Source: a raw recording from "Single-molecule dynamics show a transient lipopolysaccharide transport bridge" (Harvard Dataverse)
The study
The authors label one subunit of the machine at a time (LptA, B, C, D or E) and image single molecules in bacteria, inferred to be live Escherichia coli. By general knowledge, these proteins carry LPS from the inner to the outer membrane. Recordings are either fast, for tracking, or slower, for spot lifetimes.

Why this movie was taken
It is one of several lifetime recordings of labelled LptC, the inner-membrane-anchored subunit, in untreated cells; the collection allows spot lifetimes to be compared between subunits and conditions. Grey is labelled LptC (tag and dye unknown); cell outlines are not shown. TIRF lights only the side of each cell next to the coverslip. Single panel, 150 frames 0.50 s apart, 0 to 74.8 s, the start of a 200 s recording; no stimulus is recorded. The 30.7 µm square is a spot-rich crop, enlarged to 0.080 µm per pixel, lightly smoothed, with a static background subtracted and fixed contrast; the brightest objects saturate. There is no bleach or drift correction. Spots can also vanish by bleaching, blinking or leaving the lit zone, and some may be dye stuck to glass.

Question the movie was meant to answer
How long do individual LptC spots stay visible, and do they move or stay in place?

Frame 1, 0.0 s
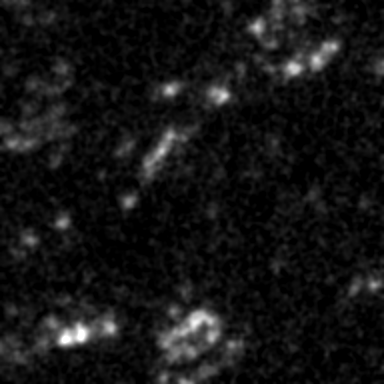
LptC is one part of the machine that moves LPS from the inner membrane to the outer surface of the Gram-negative envelope. From other work, its single transmembrane helix anchors it beside the LptB2FG transporter, which uses ATP to extract LPS; its periplasmic domain passes LPS to LptA, and the LptA bridge leads to LptD/E in the outer membrane. An LptC molecule tied through that bridge should be held nearly still, whereas an unbridged one should diffuse in the inner membrane and blur or shift between frames. The recording tests this through how long spots persist and whether they move.

At the start, labelled LptC is unevenly distributed. Several isolated compact spots fit molecules or small clusters that stayed nearly still during the exposure, though one frame cannot separate bridged LptC from dye stuck to glass. Fainter haze probably combines mobile or out-of-focus LptC with cell background. A rod-like streak and a bright ring suggest LptC signal along cell envelopes, but the ring, several micrometres across, is wide for one normal E. coli and could be a misshapen cell or neighbouring cells. In these crowded patches and the saturated paired spots, signals overlap too much to count molecules, so the isolated spots are the best ones to follow.

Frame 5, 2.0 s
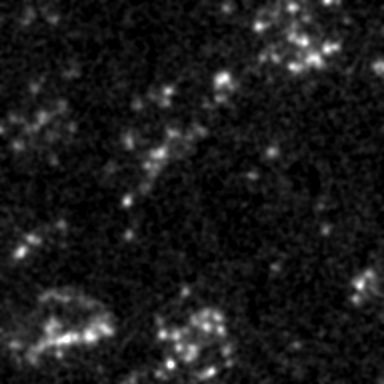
Labelled LptC seems to behave in two ways: some molecules are held in place while much of the signal rearranges within cell-sized areas in under half a second. One compact spot just beyond the end of the rod-like streak stays put in all five frames, as expected for bridged LptC, though dye stuck to glass would look the same. The streak itself breaks into separate spots, and the ring becomes a changing patch of puncta, so the ring I read as possible envelope outline is better seen as a momentary arrangement of many molecules.

This reshuffling probably combines diffusion in the inner membrane with blinking and movement into or out of the lit zone; at 0.5 s per frame, individual paths cannot be linked in the crowded patches. A lone bright spot appears at 0.5 s, barely moves, and is gone by 1.5 s. Its abrupt loss could be bleaching, blinking or release, so that short lifetime alone does not show that a bridge broke.

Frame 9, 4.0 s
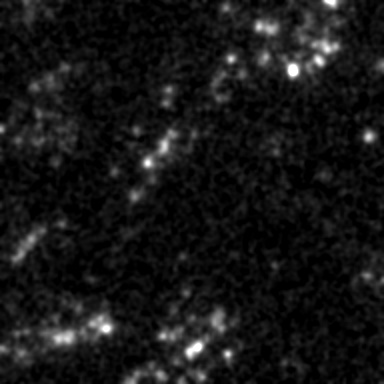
Two LptC behaviours now coexist within the same cell-sized areas: some molecules hold their position for seconds while others sweep along the envelope. In the large upper patch, a bright spot at the edge stays in place from 2.0 to 4.0 s as its neighbours rearrange. A lone, fainter spot beside the lower patch also persists. Both fit LptC held in a bridge, although crowding could hide one molecule replacing another, and dye on glass remains possible, especially for the lone spot.

The left-hand pair of spots merges by 4.0 s into an even rod about 3.5 µm long, a plausible E. coli length, probably because unbridged LptC spreads along the inner membrane during the exposure. A faint arc above the lower-left streak fades within about 0.5 s, suggesting equally transient signal.

An isolated spot appears at 3.5 s and has not moved by 4.0 s, consistent with capture or a dye switching on. Taken together the crowded patches are about as bright as at the start, so bleaching has not yet emptied the labelled pool. A single molecule can still bleach or blink, so single disappearances cannot be read as bridge breakage.

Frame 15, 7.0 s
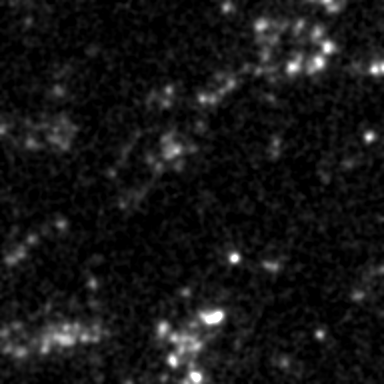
LptC molecules held in place are now outlasting several seconds of rearrangement around them. The isolated spot that appeared at 3.5 s is still in place at 7.0 s, and the bright edge spot of the large upper patch has kept its place since the start, about 7 s, although its brightness varies. A faint spot above the lower patch has also stayed put since the first second. LptC captured in a bridge would behave this way; dye on glass remains an alternative for the isolated spots. The lone spot beside the lower patch fades by about 5.5 s, so holding times or dye survival vary.

The rest of the LptC remains mobile. The central streak draws out into a rod at 5.0 s and is a loose cluster by 6.0 s, probably as unbridged molecules diffuse in the inner membrane.

New signal also arrives: an isolated spot emerges faintly at 6.5 s and is bright at 7.0 s, while the lower patch regains bright puncta. Bleaching alone therefore cannot explain the changing brightness; blinking or LptC entering the lit membrane must contribute.

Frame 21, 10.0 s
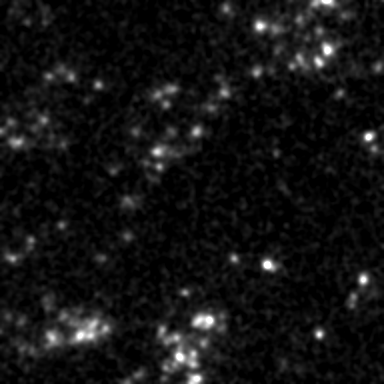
Immobile signal keeps outlasting the surrounding rearrangement, and a new static spot has joined it. Beside an isolated spot that persists but is dimmer at 10.0 s, an elongated, faint patch sharpens at 7.5 s into a bright spot and then holds its position. A diffusing LptC stopping in a bridge could do this, but no shifting signal has marked a cell at that place, so dye landing on glass or switching on is at least as likely. The faint spot above the lower patch also endures, while the bright spot at the outer corner of the large upper patch stays put despite fluctuating brightness.

In the lower patch, the saturated cluster loses much of its brightness between 8.0 and 8.5 s, then regroups as a dimmer pair. Such a sudden loss could be bleaching, dispersal or exit from the lit zone, so it gives no bridge lifetime. Elsewhere, the central streak draws out and breaks into puncta again, probably from diffusing LptC.

Many spots soften together around 9.0 s and later sharpen, probably through focus drift; that shared dimming should not count as LptC release.

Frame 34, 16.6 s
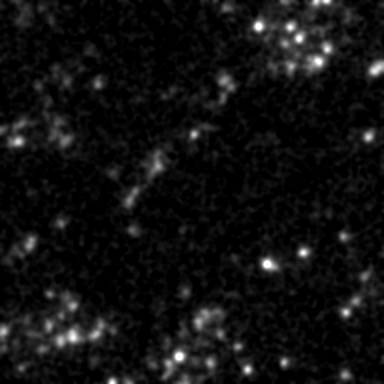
Labelled LptC continues to sort into held and moving signal, with holding times that vary widely. The slightly elongated, bright isolated spot that sharpened at 7.5 s has stayed in place for about 9 s, while its dimmer neighbour drops sharply at 10.5 s and leaves a faint remnant until about 12 s. Two other bright isolated spots vanish or fade sharply between 10.5 and 11.5 s. Beside the lower patch, a new spot switches on at 12.6 s and a site that had been faint since early on brightens in the same second; both still hold position at 16.6 s. These lifetimes fit LptC joining and leaving bridges, but blinking, bleaching and adherent dye could produce the same pattern, and stepwise dimming suggests that some sites hold more than one dye.

In crowded areas, LptC redistributes faster. The lower-left signal gathers into a bright rod, then a tight pair at 12.0 s, and disperses into dimmer puncta by 16.6 s. The lower patch's bright pair keeps its place until 14.6 s, then dims within a second, so part of this clustered signal was also held. General softening at 14.6 s again suggests focus drift, making losses around then weak evidence of release.

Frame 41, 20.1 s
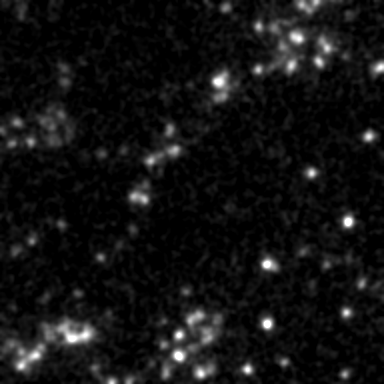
Held signal is being lost and gained around a small set of long-lived spots. The slightly elongated isolated spot has now stayed in place for about 12.5 s and the faint spot above the lower patch for about 20 s. The bright neighbour of the former dims sharply between 17.1 and 17.6 s but leaves a faint remnant that is still there at 20.1 s. Other spots stay sharp, so focus drift is an unlikely cause; one of several dyes going dark fits better than one LptC leaving a bridge.

A new isolated spot, absent at 18.6 s, is present at 19.1 s and still in place at 20.1 s; two more appear by 20.1 s. These could be LptC captured in bridges, dyes switching on, or dye landing on glass.

In the lower-left patch, LptC keeps regrouping, from a bright rod through a tight pair at 19.6 s to an arc at 20.1 s. The places visited by shifting signal so far add up to rods under 1 µm wide, several to a patch, as expected for LptC diffusing within the membranes of neighbouring E. coli. The three central groups fall in such rods, so they are probably separate cells. The bright isolated spots mostly lie outside any rod, which makes dye on glass a strong alternative for them.

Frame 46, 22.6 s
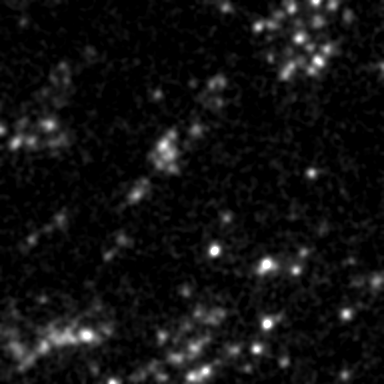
LptC keeps turning over spot by spot, with abrupt losses beside much longer holds. One bright isolated spot disappears between 20.1 and 20.6 s and another dims at 22.1 s and is gone by 22.6 s, while nearby spots stay sharp. One-step loss fits release from a bridge, but single-dye bleaching or blinking looks identical. New spots appear at 21.1 and 22.1 s and stay in place, as captured LptC would, or a dye switching on.

The elongated spot has now lasted about 15 s, but its tail changes sides. It may contain several molecules, so its duration should not be read as one LptC's holding time.

In the large upper patch, a spot held until 21.1 s stretches into a short line at 21.6 and 22.1 s, perhaps LptC starting to move or neighbours overlapping. The lower patch gathers into a saturated pair at 21.1 s and disperses by 22.6 s, while the central groups reshape without closing their main gaps, further supporting confinement within separate cells.

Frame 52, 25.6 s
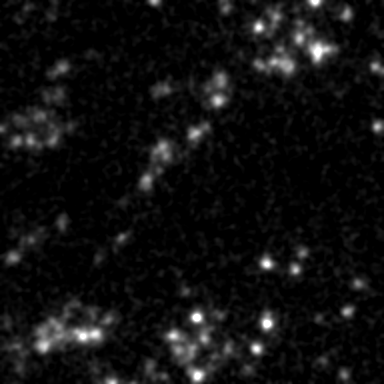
Held signal again ends abruptly at some sites while lasting at others. The bright isolated spot beyond the central streak keeps its place and brightness to 23.6 s and is gone at 24.1 s; another farther toward the large upper patch is lost between 22.6 and 23.1 s. Neighbours stay in place and compact, so focus loss is unlikely, but release, bleaching and blinking remain indistinguishable.

The long-lived elongated spot loses its tail by 23.6 s and continues as a rounder core, now about 18 s old. That supports several molecules at one site, one leaving or going dark. The faint spot above the lower patch also persists.

Mobile LptC keeps rearranging: the lower patch shows two neighbouring spots at 25.1 s but only one bright spot at 25.6 s. From 24.1 to 25.1 s, signal bridges the large upper patch and the nearest central group, which lie almost end to end. The gap between that group and the next stays dark throughout, so LptC still seems confined to separate cells, some of them touching or nearly so.

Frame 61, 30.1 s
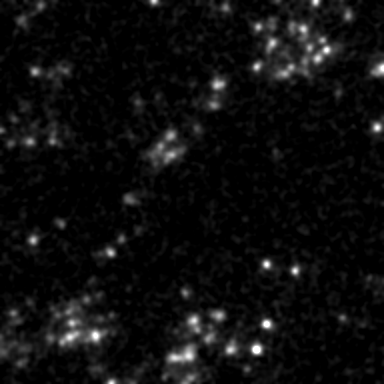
LptC molecules seem to switch between moving and held states at several sites, most convincingly in an isolated rod-shaped cell near the lower-left patch. There, a faint smear narrows into a streak at 27.1 s, then into a compact spot that stays put from 28.1 to 30.1 s. The cell's total signal hardly changes while the streak condenses, so mobile LptC gathering or being captured in a bridge fits better than a new dye lighting up. In the cell below the central streak, one faint spot stays in place throughout, while its partner sits about 1 µm nearer between 27.1 and 28.1 s, then keeps roughly that position to 30.1 s. That too fits diffusion followed by capture, though another molecule lighting up could mimic it.

In the lower patch, the brightest spot is lost between 26.6 and 27.1 s, and a dimmer one reappears at nearly the same place at 28.6 s. Blinking or a second LptC occupying the site would explain this, so its first loss was not necessarily release.

Four bright isolated spots never move, including the long-lived core, now about 22 s old; stuck dye remains possible. The upper patch resolves into many puncta at 30.1 s, partly through sharper focus.

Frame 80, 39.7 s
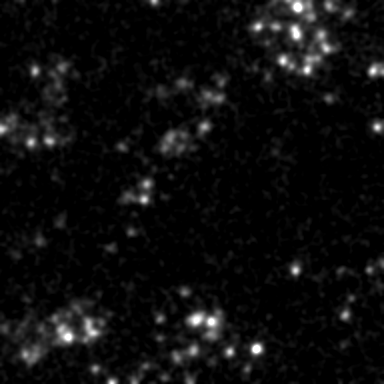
LptC keeps switching between held and mobile states, and some holds now end quickly. In the isolated rod-shaped cell near the lower-left patch, the spot held since 28.1 s elongates at 31.1 s and is gone by 32.1 s. Signal elsewhere in that cell rises as the spot fades, as release of a held LptC back into the inner membrane would produce, although other mobile molecules could supply it. In the small cell below the central streak, one spot keeps its place to 33.6 s and a faint streak appears nearby at 35.1 s, so the capture I suggested there was at most brief.

Two of the four bright isolated spots vanish together between 30.1 and 30.6 s while the saturated one stays sharp, so focus drift is unlikely; release and single-dye bleaching or blinking look alike. The other two last to 39.7 s, as does the faint spot above the lower patch, now visible for nearly 40 s. Such long holds fit bridged LptC or adherent dye. A spot beside the lower patch is missing from about 33 to 36 s and back at the same place by 36.6 s, through blinking or a second LptC, so loss need not mean release.

The lower-left patch keeps reshuffling, from line to saturated cluster to scattered puncta, probably through LptC diffusing in the inner membrane.

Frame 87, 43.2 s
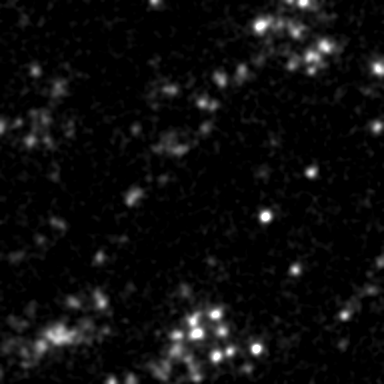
Labelled LptC gains new held spots while mobile signal keeps reshuffling. A bright isolated spot, absent at 40.7 s, is at full brightness by 41.2 s and has not moved by 43.2 s; another is faint at 42.7 s and bright at 43.2 s. Neither emerges from a visible streak or haze, and both lie outside the rods filled by mobile signal, so dye landing on glass or switching on is likelier than diffusing LptC being captured in a bridge.

In the lower patch, one of the bright pair fades at 40.2 s and its site is bright again by 41.7 s, while its partner keeps its place to about 42 s. By 42.2 s two bright spots are present elsewhere in the patch and at the refilled site, and they stay nearly in place to 43.2 s, as successive captures or blinking could produce. The neighbouring saturated spot and the faint spot above the patch persist throughout.

Around 40.7 to 41.2 s, signal bridges the large upper patch and the nearest central group in an almost continuous chain of puncta, then separates again. The gap to the next central group stays dark, so this looks like molecules in several end-to-end cells showing at once, not one continuous envelope.

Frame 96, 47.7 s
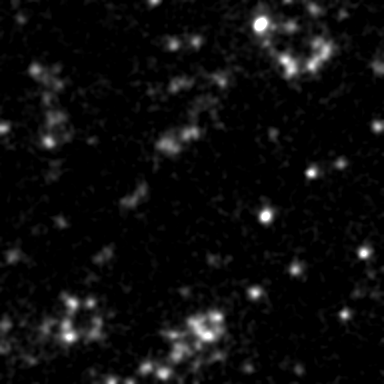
Held signal turns over at several sites here, while a core of spots keeps its positions. The saturated spot beside the lower patch is still bright at 46.7 s and gone by 47.2 s, after about 25 s in place, while other isolated spots stay sharp, so focus drift is unlikely; release, bleaching and blinking still look alike. Two new isolated spots appear, one by 45.2 s and one by 46.2 s, and stay in place to 47.7 s. Neither shows an approach path, so capture cannot be separated from a dye switching on or sticking.

The edge spot of the large upper patch brightens to saturation and its centre shifts by only about 0.15 µm. A second labelled LptC lighting up or settling right beside the first would do this, or a dark dye recovering.

In the lower patch, one bright site lasts through 45.2 s, then is lost by 46.2 s. Mobile LptC keeps redistributing: the chain of puncta beside the upper patch returns at 44.2 s, is still there at 46.7 s and has broken up by 47.2 s, and the lower-left band resolves into a loose ring of puncta, probably another passing arrangement of diffusing molecules.

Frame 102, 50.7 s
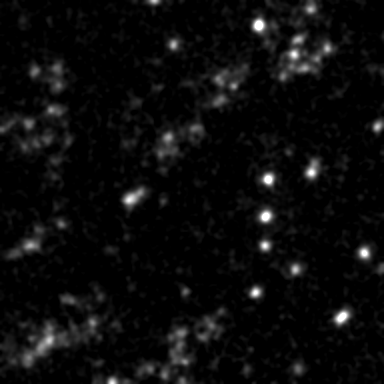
Several held-looking spots appear almost together while mobile LptC keeps moving elsewhere. Two compact isolated spots, absent at 49.7 s, appear at 50.2 s and hold position to 50.7 s; at 50.7 s two established spots nearby also elongate, as if a second molecule had lit up beside each. None shows an approach path, and this area has almost no moving haze. I should therefore be more cautious in linking its static spots to bridges: a cell containing both forms should usually show mobile LptC too, so stuck dye or sparsely labelled cells are serious alternatives.

The group below the central streak is more informative, because it lies in a rod where LptC has been moving. Its faint streak disperses by 49.7 s, then a bright, elongated signal returns at 50.2 s and stays to 50.7 s, fitting LptC slowing or clustering there, or blinking back on. The lower patch loses about half of its brightness after 49.7 s, perhaps through bleaching, spreading or movement out of the lit zone, yet the faint spot above it persists, now about 50 s.

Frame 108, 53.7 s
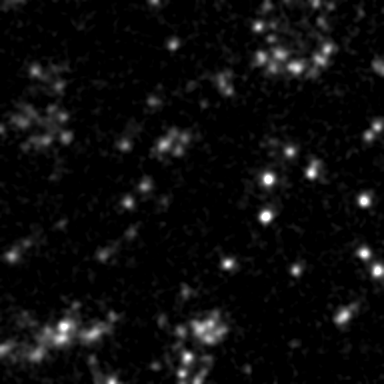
LptC recovers strongly in a patch I had thought was fading, while held molecules continue to turn over. The lower patch brightens from 51.2 s, saturates at 52.7 s, resolves into several puncta and dims again by 53.7 s. Bleaching cannot therefore be the main cause of its earlier loss; mobile LptC gathering or re-entering the lit membrane, or dyes blinking on, fits better.

Below the central streak, elongated signal shifts its bright end and becomes two spots about 2 µm apart at 53.7 s, as diffusing LptC redistributing within one cell could produce.

The edge spot of the upper patch drops sharply from saturation by 51.2 s but a dimmer spot remains, suggesting one of several dyes at that site was lost. Two isolated spots vanish together by 51.7 s while neighbours stay sharp; release, bleaching and blinking remain alike. A new spot, faint at 51.7 s and bright by 52.2 s, then stays put without a visible approach, so dye switching on or sticking is as plausible as capture.

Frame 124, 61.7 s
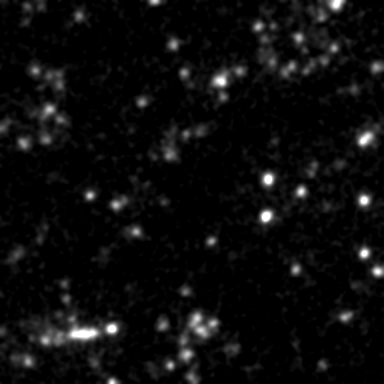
LptC again looks as if it is captured where mobile signal is also present. In the cell between the central streak and the upper patch, a short streak at 57.7 s gives way to a bright spot by 58.7 s that barely moves to 61.7 s. In the small cell below the central groups, LptC draws out into a streak at 57.7 s, condenses at 58.2 s, smears again at 59.7 s and is compact once more at 61.7 s, all near the same end of the cell. Diffusing LptC repeatedly stopping or entering a bridge fits these cases, though each spot brightens as it forms, so more molecules lighting up or entering the lit zone must contribute.

Three nearby fixed spots are weaker evidence: one lasts from 55.2 to 59.2 s, another from 56.2 s to the end, and a third from 59.2 s just past the tip of the central row. All lie outside the rods filled by moving LptC, so dye on glass is a strong alternative.

The crowded patches stay mobile: the lower one goes from arc to saturated cluster to puncta between 57.7 and 61.7 s.

At least six isolated spots keep their positions, as does the faint spot above the lower patch, now about 60 s. One isolated spot is lost by 54.2 s and another by 56.2 s, so lifetimes still vary widely.

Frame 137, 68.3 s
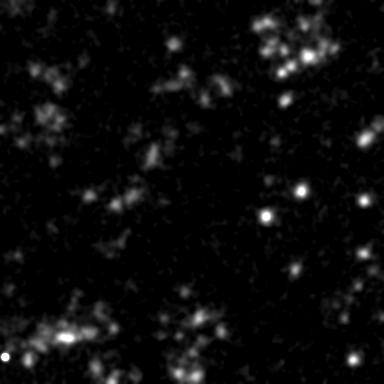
Two of the LptC captures I proposed prove brief, and how they end does not show release. In the cell next to the upper patch, the spot bright since 58.7 s is gone by 62.8 s. The loose puncta left behind were mostly present before, and signal in the rest of the cell does not rise as the spot is lost, so bleaching or exit from the lit zone fits at least as well. In the cell below the central groups, the compact spot looks double at 62.8 s, is single again at 63.3 s and is gone by 64.8 s; diffuse streaks occupy that cell only at 67.3 to 68.3 s, as other mobile LptC could produce.

Just above, two spots keep their positions throughout while LptC in the rod within about 2 µm shifts and smears. Both fixed spots lie outside the rod, one just past its tip, so they may be stuck dye beside a cell of mobile LptC.

Among isolated spots, one drops by 62.2 s but leaves a fading remnant, suggesting several dyes. Another brightens in place, then is gone by 64.8 s. A new spot below the upper patch holds from 65.8 s. The faint spot above the lower patch has lasted about 68 s, long enough that adherent dye stays a serious alternative. General softening at 68.3 s makes dimming there weak evidence of release.

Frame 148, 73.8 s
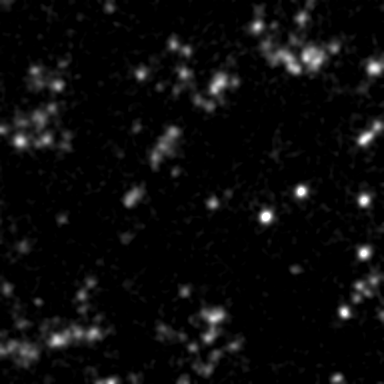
Labelled LptC is still split between fixed and moving signal. Near the upper patch, one compact spot keeps its place throughout while the signal beside it changes from arc to loop to puncta. That signal belongs to a neighbouring rod-shaped cell and the fixed spot lies outside it, so it need not be bridged LptC beside diffusing LptC; stuck dye would look the same.

Below the central groups, one fixed spot is lost by 69.3 s and the other between 71.8 and 72.3 s. In the rod between them and the central streak, smeary LptC becomes compact from 69.3 to 71.3 s. At 71.8 s the whole cell dims to about a third, without the signal spreading, so bleaching or exit from the lit zone fits better than release. A compact spot returns at 73.3 s and draws out into a short rod by 73.8 s, as one molecule moving again or several replacing each other could do. The central streak meanwhile forms a thin line and then a rod.

Among isolated spots, the one below the upper patch goes between 70.3 and 71.3 s, after about 5 s; another appears by 69.8 s and is gone by 73.8 s. Four bright ones never move, and the faint spot above the lower patch has now lasted nearly 74 s. Visible times therefore run from under a second to over a minute, but bleaching, blinking and adherent dye keep them from being bridge lifetimes.

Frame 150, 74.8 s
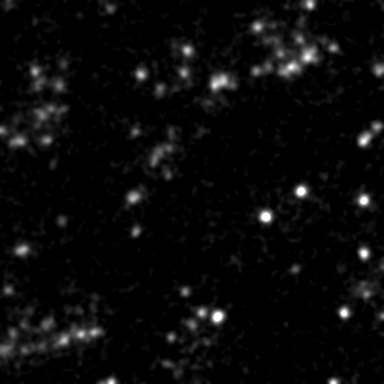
LptC is still exchanging between spread-out and compact signal as this excerpt ends. In the lower patch, an elongated bright cluster sharpens by 74.3 s into a saturated spot that keeps its place at 74.8 s, while the puncta around it fade or disperse. The same place was already compact at 71.3 and 73.3 s and spread out at 73.8 s, so LptC may be returning to a favoured position near a cell end. Mobile LptC caught in a bridge would do this, but a dye brightening beside fading neighbours would look similar, and the last two frames are too few to call it held. In the cell next to the upper patch, signal likewise gathers into a saturated spot at 74.3 s and has broadened again at 74.8 s. Below the central groups, the short rod becomes compact by 74.8 s as a smear next to it gives way to a spot, while the central streak dims into a faint arc, as unbridged LptC diffusing in the inner membrane could produce.

One isolated spot is lost between 73.8 and 74.3 s while several bright neighbours stay fixed, and the faint spot above the lower patch has spanned the whole excerpt, about 74 s. The recording continues to 200 s, so spots still present here have only minimum lifetimes.

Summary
LptC is anchored in the inner membrane beside the LptB2FG transporter. In other work, it passes LPS to LptA, whose bridge reaches LptD/E in the outer membrane (PMC8727689). Tying an inner-membrane protein to the outer membrane can restrict its movement, as shown for TolA (PMC5852019), so bridged LptC should stay nearly still and unbridged LptC should diffuse. This movie shows signal of both kinds. Mobile signal rearranges within 0.5 s (0 to 2 s), and over time it fills rods about 0.8 to 1 µm wide, so the crowded patches and the central row are groups of separate E. coli. Signal in the crowded patches roughly halves by 74.8 s, probably through bleaching, yet the lower patch dims and recovers (49.7 to 52.7 s), so bleaching alone does not explain its changes. Fixed spots include the upper patch's edge site and a faint spot above the lower patch, both visible for essentially the whole excerpt. Many bright fixed spots lie outside any rod and switch on within a frame or two. Inside one isolated cell, a streak condenses into a spot (27.1 to 28.1 s) that holds to 30.6 s and then spreads and fades. Held and mobile signal still coexist at 74.8 s.

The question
Partly. Spots do both: many stay in place, while signal inside cells shifts between frames. Visible times run from about 1 s (the 0.5 s spot, gone by 1.5 s) through several seconds (65.8 to 70.8 s) to over a minute. Abrupt losses with sharp neighbours (20.1 to 20.6, 23.6 to 24.1, 30.1 to 30.6 s) argue against focus drift but not against bleaching or blinking. Spots present at 0 or 74.8 s have only minimum durations. Paths in crowded patches cannot be linked at 0.5 s, and many of the longest-lived fixed spots lie outside the cells and may be dye on glass, so these times are not bridge lifetimes. The best capture-and-release evidence is the isolated cell at 27.1 to 31.6 s, where total signal changes little as the spot forms and rises elsewhere as it fades. Apparent captures at 57.7 to 64.8 s end without such a rise.

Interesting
1. Bright fixed spots increase in an area with no visible cells, from about two to four at a time before 45 s to seven to nine afterwards, without visible approach. Dye landing on glass or switching on seems likelier than new bridges (fairly sure). In two other recordings of labelled LptC, spots fixed for ten frames or more were rarer (under 1% of bright spots, about 4% here). Unlabelled-protein controls, cell outlines and a dye-only coverslip would test this.

2. The upper patch's edge site keeps its position while its brightness about doubles, its centre shifts by about 0.15 µm, and it drops sharply to a dimmer spot by 51.2 s. Several LptC molecules might share or successively use neighbouring sites, such as clustered bridges (low confidence; blinking or adherent dye fits too). Step counting, two-colour imaging with LptD and sparser labelling could separate these.

3. Holds inside cells among mobile LptC often lasted only a few seconds (28.1 to 30.6, 58.7 to 62.2 s), and some places near cell ends were refilled repeatedly (the lower patch from 71.3 to 74.8 s). Short-lived encounters might precede stable bridges (low confidence). Fast tracking, varied illumination to correct for bleaching, and LptA depletion or bridge-disrupting LptC mutants would test whether these holds depend on the bridge.

